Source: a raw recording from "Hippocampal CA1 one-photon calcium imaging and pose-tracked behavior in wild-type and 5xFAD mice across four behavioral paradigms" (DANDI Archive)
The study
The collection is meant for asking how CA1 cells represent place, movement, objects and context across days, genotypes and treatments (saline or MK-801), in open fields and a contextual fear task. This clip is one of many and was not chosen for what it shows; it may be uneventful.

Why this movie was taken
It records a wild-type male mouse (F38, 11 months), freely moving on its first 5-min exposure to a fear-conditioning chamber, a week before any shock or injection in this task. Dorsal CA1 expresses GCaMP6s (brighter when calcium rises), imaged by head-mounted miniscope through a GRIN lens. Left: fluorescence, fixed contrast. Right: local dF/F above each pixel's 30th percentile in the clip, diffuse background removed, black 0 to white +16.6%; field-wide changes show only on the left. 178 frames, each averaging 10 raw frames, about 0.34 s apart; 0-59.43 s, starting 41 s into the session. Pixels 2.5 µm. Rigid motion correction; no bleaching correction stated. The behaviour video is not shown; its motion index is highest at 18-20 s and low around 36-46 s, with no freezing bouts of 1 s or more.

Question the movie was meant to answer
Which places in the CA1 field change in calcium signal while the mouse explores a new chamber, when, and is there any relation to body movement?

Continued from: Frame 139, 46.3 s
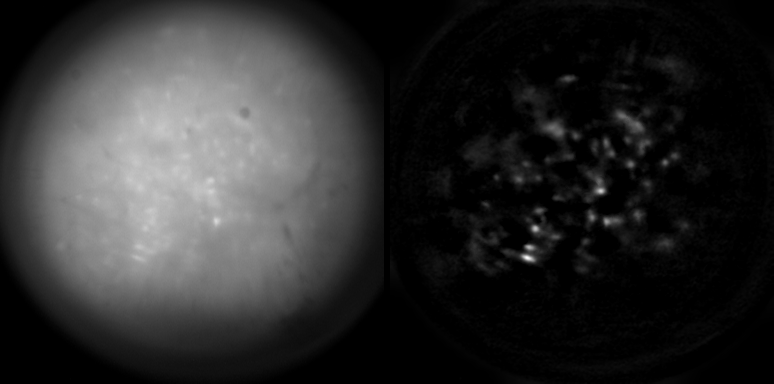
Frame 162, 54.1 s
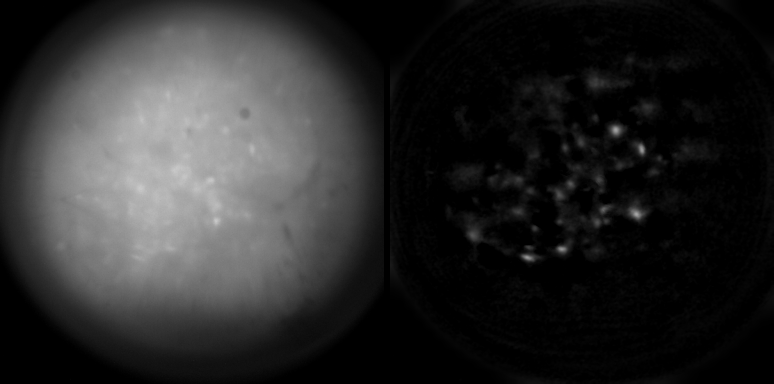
CA1 resumes strong, sequential recruitment after the low-movement period. The central spots that emerged at 46.3 s strengthen into a short column by 47.7 s, while the blurred inner-flank patch largely disappears. The compact part of that rise was therefore probably real firing, and the diffuse part brief neuropil activity or refocusing.

At 48.0-48.3 s two cells near the dark spot jump in both views. A ring there shows displacement at the same moment, but both cells then fade smoothly and are still visible at 54.1 s, which a motion artefact would not do. They lose half their signal in about five seconds, close to the usual decay in this animal, so one strong train followed by slow calcium clearance is enough. As the column fades, a cell on its outer side appears at 50.7 s, becomes the strongest source by 51.4 s, and has lost about a third of its signal by 52.7 s, again consistent with a burst followed by clearance. Several inner-flank cells also rise around 50.4-51.4 s and then ease.

The lower-side pair slowly dims as a neighbour emerges by 52.7 s. This handover could reflect changing position or attention in the chamber, but neither is shown.

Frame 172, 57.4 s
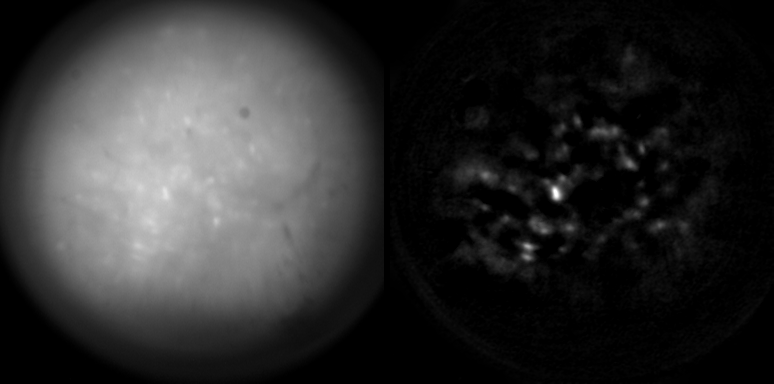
CA1 moves from slow decay into a small, near-joint recruitment. Until 55.1 s the active set mostly dims or holds, including the two cells near the dark spot and the strong outer cell, as expected when firing thins and GCaMP6s releases calcium. By 55.7 s a central cell jumps together with a source just below the two dark-spot cells and a diagonal string on the lower outer side. The central cell is the strongest by 56.4 s, in both views, and gains again by 57.4 s, so it has probably fired more than one burst.

The recruitment then splits. The string and the dark-spot source fade while an elongated patch nearer the dark spot, cells below the centre and the lower-side pair strengthen by 57.4 s. Shared drive followed by separate local bursts would fit, but so few sources start together that chance alignment could produce it. Raw fluorescence rises by 5-8% from centre to rim, haze shifts abruptly at 55.7 s and a faint disk appears by 56.7 s, so refocusing may contribute to the diffuse gains; the central cell's persistence is more secure. The first step falls in a spell of raised movement (index 491 at 54-56 s), the second after it has fallen to 212, so movement alone does not time both.

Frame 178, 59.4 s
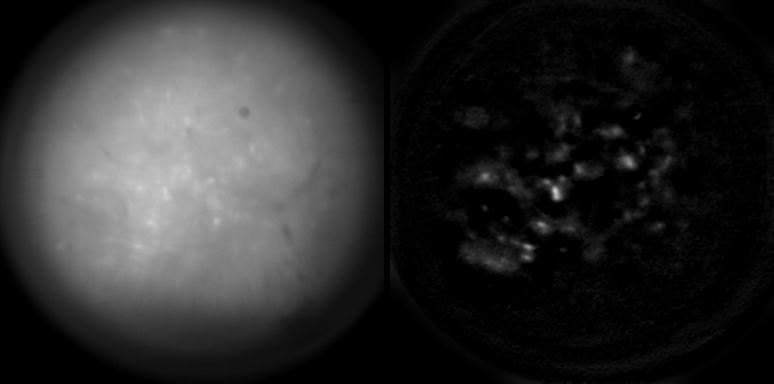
CA1 ends the clip winding down from the last recruitment, with one local exception. The central cell stays strong until about 58.1 s, then dims gradually to 59.4 s. The cells below it, the lower-side pair and the outer string also ease, as expected when trains stop and GCaMP6s releases calcium. Against this, the source below the elongated patch near the dark spot becomes stronger and more compact by 58.1-58.4 s and remains visible while that patch fades, so local spiking has probably resumed there.

At 59.4 s a broad patch beside the lower-side pair brightens abruptly, and small lobes appear near the central cell. The patch gains within a single frame, along the edge of a shifting out-of-focus disk, so displacement is a much better explanation than new neuropil activity.

Across the minute, CA1 recruits cells locally and sometimes jointly, in both active and quiet spells, while the local signal above baseline falls to about half. Raw fluorescence falls by roughly a fifth at the centre and a tenth nearer the rim, so bleaching or illumination may add to a real loss of active cells. Movement may contribute, but does not by itself explain the pattern; place coding cannot be tested without position.

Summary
In CA1, a sparse subset of cells, probably mostly pyramidal although the CAG promoter is not cell-type specific, is active at any moment. GCaMP6s reports each train as a quick rise followed by a slow fade; here the brightest transients lose half their height in about 4 s. A tight central group dominated at 0 s, then individual cells joined and faded on separate schedules. Sources started together more than chance alignment would give near 1.0, 6.0-6.4, 21.5-21.8, 24.5-25.2 and 36.3-36.9 s, with a smaller, borderline group at 4.0-4.7 s. Far fewer did so during the 18-20 s movement peak or at 55.7 s. Between these episodes, local handovers continued, including a shift to the outer side by 15.8 s, a slow rundown from 40.3 to 45.0 s and renewed recruitment from 46.3 s. Over the minute the local signal fell to about half, mostly in the first 30 s, and the leading sources changed. Raw fluorescence fell by about 20% at the centre and 10-12% farther out. Fewer active cells and bleaching or illumination could both contribute; clips from two other wild-type mice show no comparable steady fall. Shared input followed by separate bursts would fit, but neither inputs nor spikes were recorded.

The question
The movie answers this partly. Where and when is fairly clear for compact sources: the central group (0.0 s), scattered central and lower cells (7.4 s), the outer cell and the source beside the dark spot (21.8 s), then central cells, cells near the dark spot and the lower-side pair (36.9 s). Field-wide surges such as that at 6.4 s are nearly equal from centre to rim, so they are weak evidence of firing, and the broad patch at 59.4 s is most likely displacement. The relation to movement is unresolved. Onset counts show no overall relation to the motion index. Two strong joint recruitments, at 6.0-6.4 and 36.3-36.9 s, fell at the start of the two quietest spells, yet other quiet spells (38-40 and 58-60 s) had few onsets, and the 30-32 s movement bout had almost none. After removing the slow decline, local signal tends to be lower when movement is higher, but among two other wild-type mice one shows this sign and one the opposite. Place cannot be tested without position.

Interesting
1. Separate sources rose nearly together, most clearly at 6.0-6.4, 24.8 and 36.6 s, not at the movement peak. This could reflect shared input. In other work, CA1 ensembles in novel exploration synchronise outside contralateral ripples, locked to theta [PMC12517686], so ripples are only one candidate. Confidence is moderate for the compact cells and low for the cause. Test by extracting cells at full frame rate, comparing synchrony with shifted traces and motion-correction shifts, and recording field potentials.

2. The lower-side pair rose near 37 s, its lower cell rose again near 41 s and took about 10 s to halve, roughly twice the usual time, and both rose slightly near 57.5 s. This could mean repeated firing, perhaps tied to a location or behavioural state, or slow calcium clearance. Persistence is fairly secure and its meaning is not. Test with spike inference, tracked position and later sessions.

3. Neighbours often took over from one another, as on the outer side at 14.8-18.8 s. This could reflect local input or inhibition, although optical overlap could mimic it. Confidence is low. Test by demixing sources and relating correlation to distance, ideally with two-photon imaging.

